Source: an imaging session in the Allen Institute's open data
# A motionless grating in a restless visual cortex

In the primary visual cortex (V1) of this mouse, hundreds of neurons changed their minds when the animal began to run. Offered two versions of a pattern of vertical stripes, they preferred one at rest and the other during running. Of 326 cells with a clear preference in both states, 318 reversed it. Cells choosing between two versions of horizontal stripes almost all stayed loyal.

The likeliest explanation is that the cells' tuning did not change: they report where stripes fall on the retina, and running moved the eye sideways. The eye itself could not be checked here, but the population's activity carries several signatures of such a movement.

Each pattern stayed on the screen for many seconds, which exposed two other things that brief flashes would hide. After a change of orientation, a third of the strongly driven cells took seconds to build up their response. And when the mouse sat still in front of the stripes, the whole imaged column repeatedly fell into a rhythm of 3.7 beats per second.

## The circuit and the experiment

V1 receives the retina's output through the thalamus, mainly in layer 4, and passes it to the layers above and below. Many of its neurons prefer edges of one orientation. So-called simple cells also care about spatial phase, meaning exactly where the light and dark bars lie. Complex cells tolerate shifts of the bars.

The mouse, a five-month-old female, expressed the fast calcium indicator jGCaMP8s, concentrated in cell bodies, under a driver active in both excitatory and inhibitory neurons. The two classes cannot be told apart here, though most cortical neurons are excitatory. Eight planes, each 400 µm across, were imaged 10.7 times a second at nominal depths of 51 to 323 µm. They held 3,359 cell bodies after likely duplicates were set aside. Response sizes below are percentage changes in fluorescence.

The session belonged to the first stage of training on a change-detection task. The mouse was head-fixed on a disc and free to run. For 30 minutes a static grating stayed on the screen, switching between vertical and horizontal every 6 to 12 seconds with no blank between. Each of the 239 switches brought a drop of water, whatever the mouse did. Five minutes of grey screen came before and after, and ten repeats of a 30-second film ended the session.

Each orientation came in two versions, one rotated 180° from the other. The cells' behaviour indicates that this rotation exchanges the light and dark bars. Calling the two axes vertical and horizontal follows the usual display convention.

The mouse licked after 72 of the first 80 switches, 24 of the next 80 and 8 of the last 79. In the second half it ran in bouts, ending with about six minutes near 30 cm/s. Below, "rest" means under 1 cm/s (65 presentations) and "running" means over 10 cm/s (80 presentations).

## Running reverses preferences along one axis only

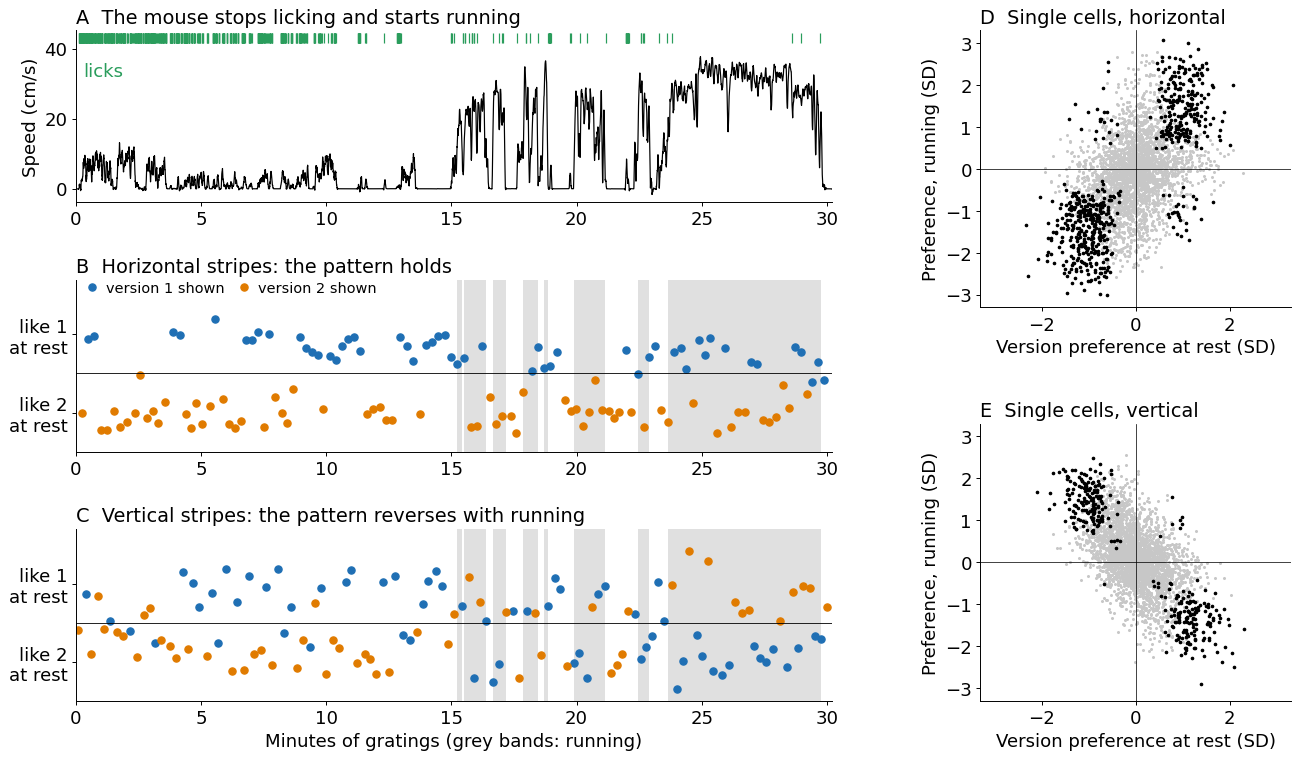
Most cells driven by horizontal stripes distinguished the two versions sharply, as simple cells should. Among 614 such cells, the weaker version evoked a median 19% of the response to the stronger one, measured on presentations not used to choose the preference. Three quarters of the cells gave less than half.

Those preferences survived running. Of 626 cells with a significant preference in both states (black points in panel D), only 8% reversed it. For vertical stripes the figure was 98% (panel E). Reversal dominated every plane from 81 to 323 µm, and it was equally clear in raw fluorescence, before any correction for surrounding tissue.

The population therefore gave a systematically wrong answer. Activity patterns recorded at rest identified the horizontal version on 40 of 42 running presentations, but the vertical version on only 2 of 38 (panels B and C). The information had not gone, since patterns from other running presentations identified 36 of those 38. Orientation itself was safe: resting patterns told vertical from horizontal on all 80 running presentations, and 95% of cells with an orientation preference in both states kept it.

Running came late, so slow drift or fading thirst might have been responsible. But the old arrangement usually returned in the mouse's few pauses. Patterns from the first 15 minutes correctly identified 9 of 11 later vertical presentations at rest, against 6 of 38 during running. The focal planes moved by less than 3 µm over the session. A general rise in responsiveness with arousal would enlarge a preference rather than invert it, and neither arousal nor brain motion should single out one stripe orientation.

## The vertical-preferring cells form a ring

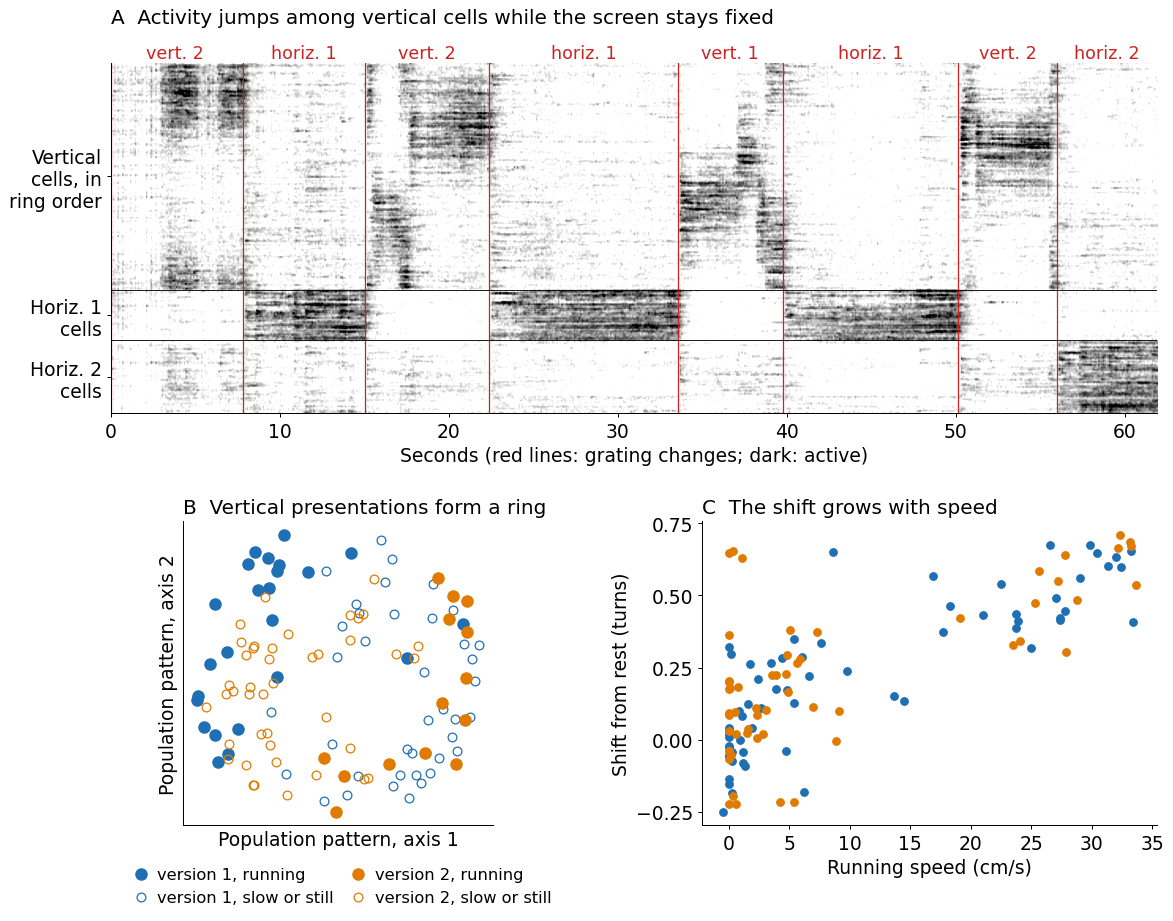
The two vertical patterns were points on a continuum. Cells preferring vertical stripes could be arranged in a circle according to when they were active together. During movement one sector was lit at a time (panel A); in stillness it was usually too faint to follow. Whole presentations also fell around a ring (panel B). In the tissue, the ring's cells were largely intermingled.

A ring is what phase-selective cells should produce. Sliding a grating sideways recruits one group after another, until a shift of one full stripe period brings back the first. Exchanging light and dark bars should then equal half a turn, and it did. Successive vertical presentations of opposite versions lay on average 0.48 turns apart.

Running also turned the ring, by an amount that grew with speed (panel C, each version relative to its resting position). The shift was about 0.1 turn at 1–5 cm/s, 0.36 at 10–20 cm/s and 0.6 above 28 cm/s. Speed fitted these positions better than any time-shifted copy of the speed record, although among running presentations the shift also grew with time. Running presentations averaged half a turn, which is why preferences appeared to reverse so neatly.

Within the ring, cells kept their places. Across 1,232 vertical-preferring cells, the preferred position differed by a median of only 0.05 turns between running and other presentations. Ring position, read from cells in other planes, predicted a median 17% of a cell's variation between presentations. The version actually on the screen, taken alone, predicted none.

The lit sector also jumped while the screen stayed fixed. There were 85 jumps larger than a sixth of a turn, in 54 of the 120 vertical presentations. A typical jump covered 0.3 turns and was largely complete in 0.3 seconds. The column jumped as a unit: for 83 of 84 jumps found in the four deeper planes, the four upper planes made a matching step. Jumps came about 18 times a minute during irregular movement, but only 3 to 4 times a minute in steady running or, when detectable, at rest. The two horizontal groups never exchanged places within a presentation.

Other work supplies a natural cause. Head-fixed mice make rapid, mainly horizontal eye movements, about 12° in one study, when they attempt to turn their heads (Meyer and colleagues, 2020). A horizontal eye movement slides vertical stripes across the retina and leaves horizontal stripes nearly unchanged. On this reading the jumps are saccades, and running holds the eye about half a stripe period from its resting position. That remains an inference, and activity moving around a ring under the cortex's own dynamics is not strictly excluded.

The horizontal code was not perfectly fixed either. Cells' preferences between the horizontal versions correlated at about 0.6 to 0.8 between neighbouring four-minute stretches, but only 0.19 between the first and last. Small vertical eye shifts, arousal or real plasticity could all contribute. Behaviour is known to masquerade as drift in visual responses (Sadeh and Clopath, 2022).

## Early cells hand the grating over to late cells

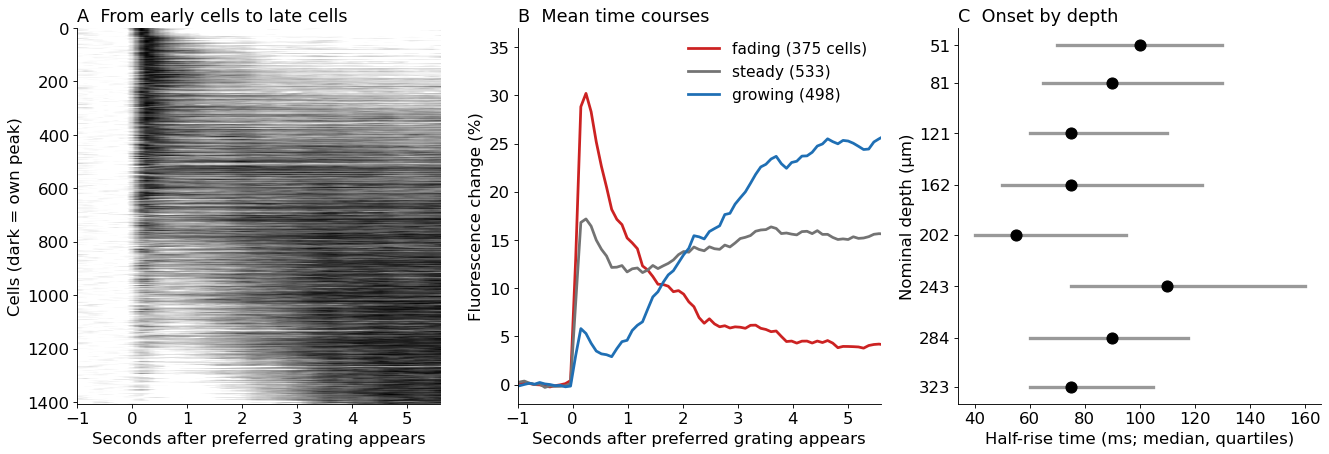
Averaged over all cells, a switch produced a brief rise in fluorescence from 6.7% to 10.9%, a dip to 4.6% at about 1.5 seconds, and a recovery. That modest average concealed opposite behaviours (panels A and B).

Among 1,406 strongly driven cells, 27% faded: their response after 3.5 seconds was less than half that in the first 0.75 seconds. They peaked at 30% about a quarter of a second after the switch and lost half of that by 1.1 seconds. Another 38% were roughly steady. The remaining 35% at least doubled their response. These growing cells averaged 4% at first and 24% late, reaching half of the late level after about 2 seconds. In the longest presentations they were still climbing at 8 seconds.

The three groups are cuts through a continuum, and all occurred at every depth. A cell's position on the continuum was highly repeatable, correlating at 0.94 between separate halves of the presentations. The figure shows the half not used to sort the cells. For horizontal gratings, early and late population patterns correlated at only about 0.4, although each repeated at about 0.9 or better.

Slow accumulation of indicator signal is a poor explanation for the growth, because the same cells lost half their signal within about 0.35 seconds of the grating's removal. The surrounding mesh of axons and dendrites, the neuropil, showed no such climb. Nor does the growth look like expectation of water. It was specific to the preferred orientation, was present in the first 40 presentations, and persisted after licking had stopped. It appeared at rest and in steady running, and for horizontal stripes, which sideways eye movements should barely refresh.

Yet growing cells were not inherently slow. When a jump of the ring landed on them, they rose from 9% to 35%, near their eventual level, in about half a second. And the session's first grating, the only one to follow grey, drew an immediate 22% from the growing cells that preferred it, against 5% on later showings, though novelty may have contributed.

Heintz and colleagues (2022) found a similar split between depressing and sensitizing pyramidal cells during ten seconds of drifting gratings. They traced it to the balance of input from parvalbumin and somatostatin interneurons. Here the slow climb seems to depend on one orientation replacing the other. A plausible mechanism is that the switch, or the preceding grating, leaves inhibition which relaxes over seconds, releasing the late cells. The population dip fits that idea but does not prove it.

## One plane leads, and the plane beneath it lags

Cells at 202 µm answered a switch first (panel C above). Their median time to half of the initial peak was 55 ms, against 75 ms at 121 and 162 µm and 90 to 100 ms in the two uppermost planes. Just 41 µm below the leaders lay the slowest cells, at 110 ms. Deeper still, responses quickened again, to 90 ms at 284 µm and 75 ms at 323 µm.

These times are finer than the imaging interval because switches fell at many different moments between frames, and the differences are more trustworthy than the absolute values. Scanning order cannot explain them. The fastest and slowest planes were each recorded simultaneously with a 75-ms plane, and the average response showed the same leader and laggard at rest and during running.

Leader and laggard both held small, densely packed cell bodies, 10.5 and 10.8 µm across, against about 13 µm in the two deepest planes. One guess is that the fast plane is the thalamus's main target in layer 4, with a less directly driven tier at the top of layer 5 beneath it. That would place both layers considerably shallower than usual, so either the nominal depths understate the true ones or these labels are wrong.

## Stillness and stripes together produce a rhythm

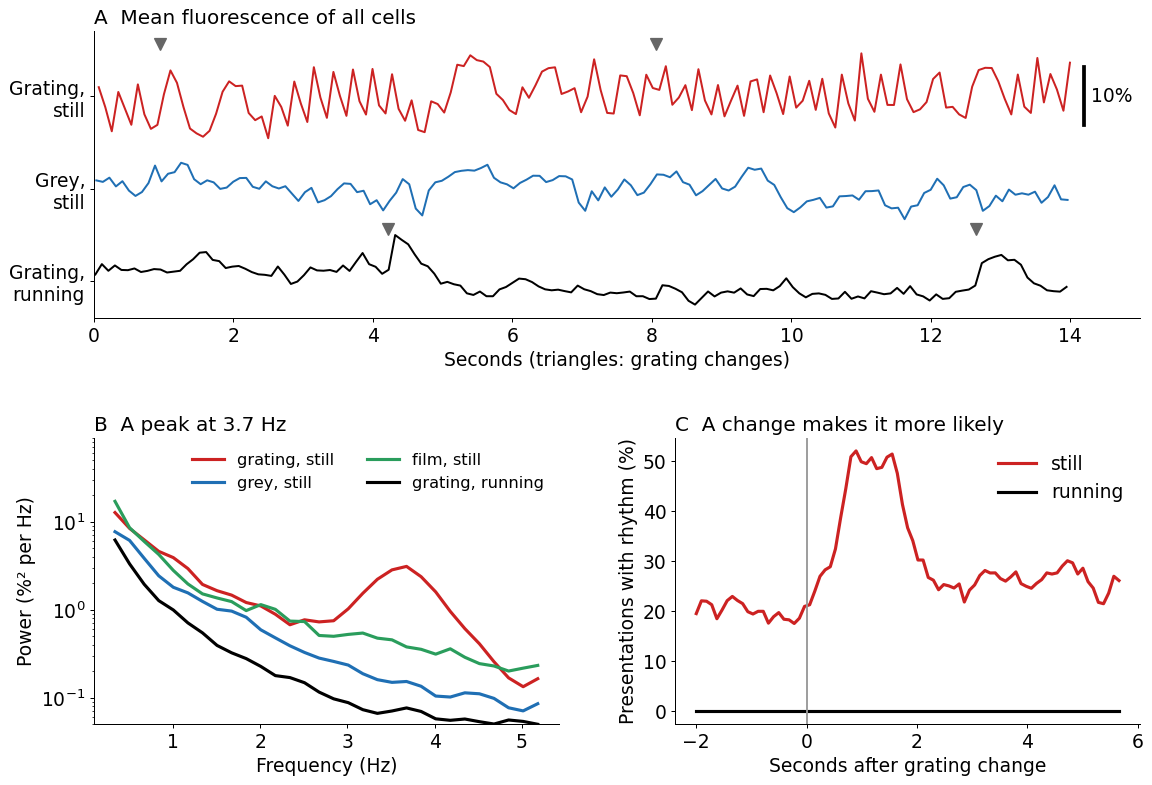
When the mouse was motionless in front of a grating, the population broke into bouts of oscillation at 3.7 Hz. There were 109 bouts during the gratings, typically lasting 1.1 seconds and at most 3.9. They filled 30% of the eight minutes of stillness.

Both ingredients seemed necessary. No bout occurred in ten minutes of running with gratings, or in six minutes of stillness facing the grey screen. Bouts filled under 1% of still time during the film. At the peak frequency, power during stillness was 20 times greater with gratings than with grey (panel B). A switch raised the chance of a bout from 21% to 47% about a second later, but bouts also arose long after switches (panel C).

Nearly the whole column took part. Some 96% of cells were measurably locked to the rhythm, with a typical amplitude of 3%, and all planes beat within about 20 ms of one another. Shared neuropil signal may inflate that fraction, but the raw oscillation was 1.8 times larger in cell bodies than around them. Brain motion should brighten some cells and dim others, whereas virtually all locked cells rose together. Cells also oscillated more strongly during their preferred grating. The staggered timing of the planes rules out a 7 Hz signal masquerading as a slower one.

The rhythm came with a weaker picture. Horizontal-preferring cells viewing their preferred grating averaged about 10% during bouts, 14.5% in the still intervals between bouts, and 24% during running.

This closely resembles the visually evoked 3–5 Hz oscillation that reduces the responsiveness of mouse V1 neurons (Einstein and colleagues, 2017). It has been linked to the loop between thalamus and cortex (Nestvogel and McCormick, 2022), although its origin is debated. One guess is that steady visual drive sets that loop ringing when arousal, unmeasured here, is low. Others do see bouts with a blank screen, so their absence here may reflect smaller bouts or a different level of arousal. The rhythm needed no practice within the session: the first bout began 1.4 seconds after the first grating appeared, before any water.

## Movement enlarges responses, and onsets weaken with time

Running roughly doubled responses, by 2.0 times for the onset of fading cells and 1.8 times for the late response of growing cells. This gain is a standard property of mouse V1. Late running masked a decline in the fading cells. At rest, their onset fell from 18% in the first ten minutes to 13% in the second half, while the late response of growing cells held at 13 to 14%. Habituation or waning arousal could explain the loss.

Licking left a faint trace. After allowing for stimulus, speed and time, cells did not detectably track the number of licks per switch. From moment to moment, however, about 7% changed around licks, against under 1% with time-shifted lick records. They were commonest in the deepest plane (19%), and four fifths dimmed. Licking typically explained under 1% of their variation, and accompanying body or brain movement could be the cause.

Only 74 cells, about 2%, responded to the arrival of all four gratings, as a general signal of change or reward would. They responded equally whether or not the mouse licked (20% and 19%). They were commonest in the top plane, at 9 of 81 cells, and might include layer 1 interneurons that receive alerting signals.

The mouse still noticed the events after it stopped licking. When running fast, it slowed from 28 to 22 cm/s about half a second after a switch. Because water accompanied every switch, the cue could have been the picture or the delivery, and a reward signal cannot be separated from a response to change. At this stage of training, the recorded circuit looks mainly like a visual one scaled by movement.

## Few cells respond to nothing

Gratings excited 63% of cells, rising from 51% in the two uppermost planes to 80% in the deepest. The film drove 80% reliably, meaning that its repeats correlated above 0.1 and above chance. Only 332 cells, or 10%, met neither standard. They were concentrated near the surface, making up 27% of cells at 51 µm and 21% at 81 µm, against 3 to 5% in the two deepest planes. This runs opposite to the loss of image quality expected with depth.

These cells were quiet but not silent, with about half the inferred activity of the grating-excited cells. Half of them were more active during grey screen than during gratings, compared with 30% of the excited cells. Counting suppression and any detectable locking to the film leaves only 61 cells, under 2%, with no visual relationship at all. Neurons that never fired would probably have escaped detection, so these fractions are lower bounds on silence.

The superficial non-responders may simply be more selective, waiting for a feature that two orientations and one film did not supply. The ring suggests a further reason why a V1 cell can look unresponsive or unreliable: the right stripes may be on the screen, yet fall in the wrong place on the retina.

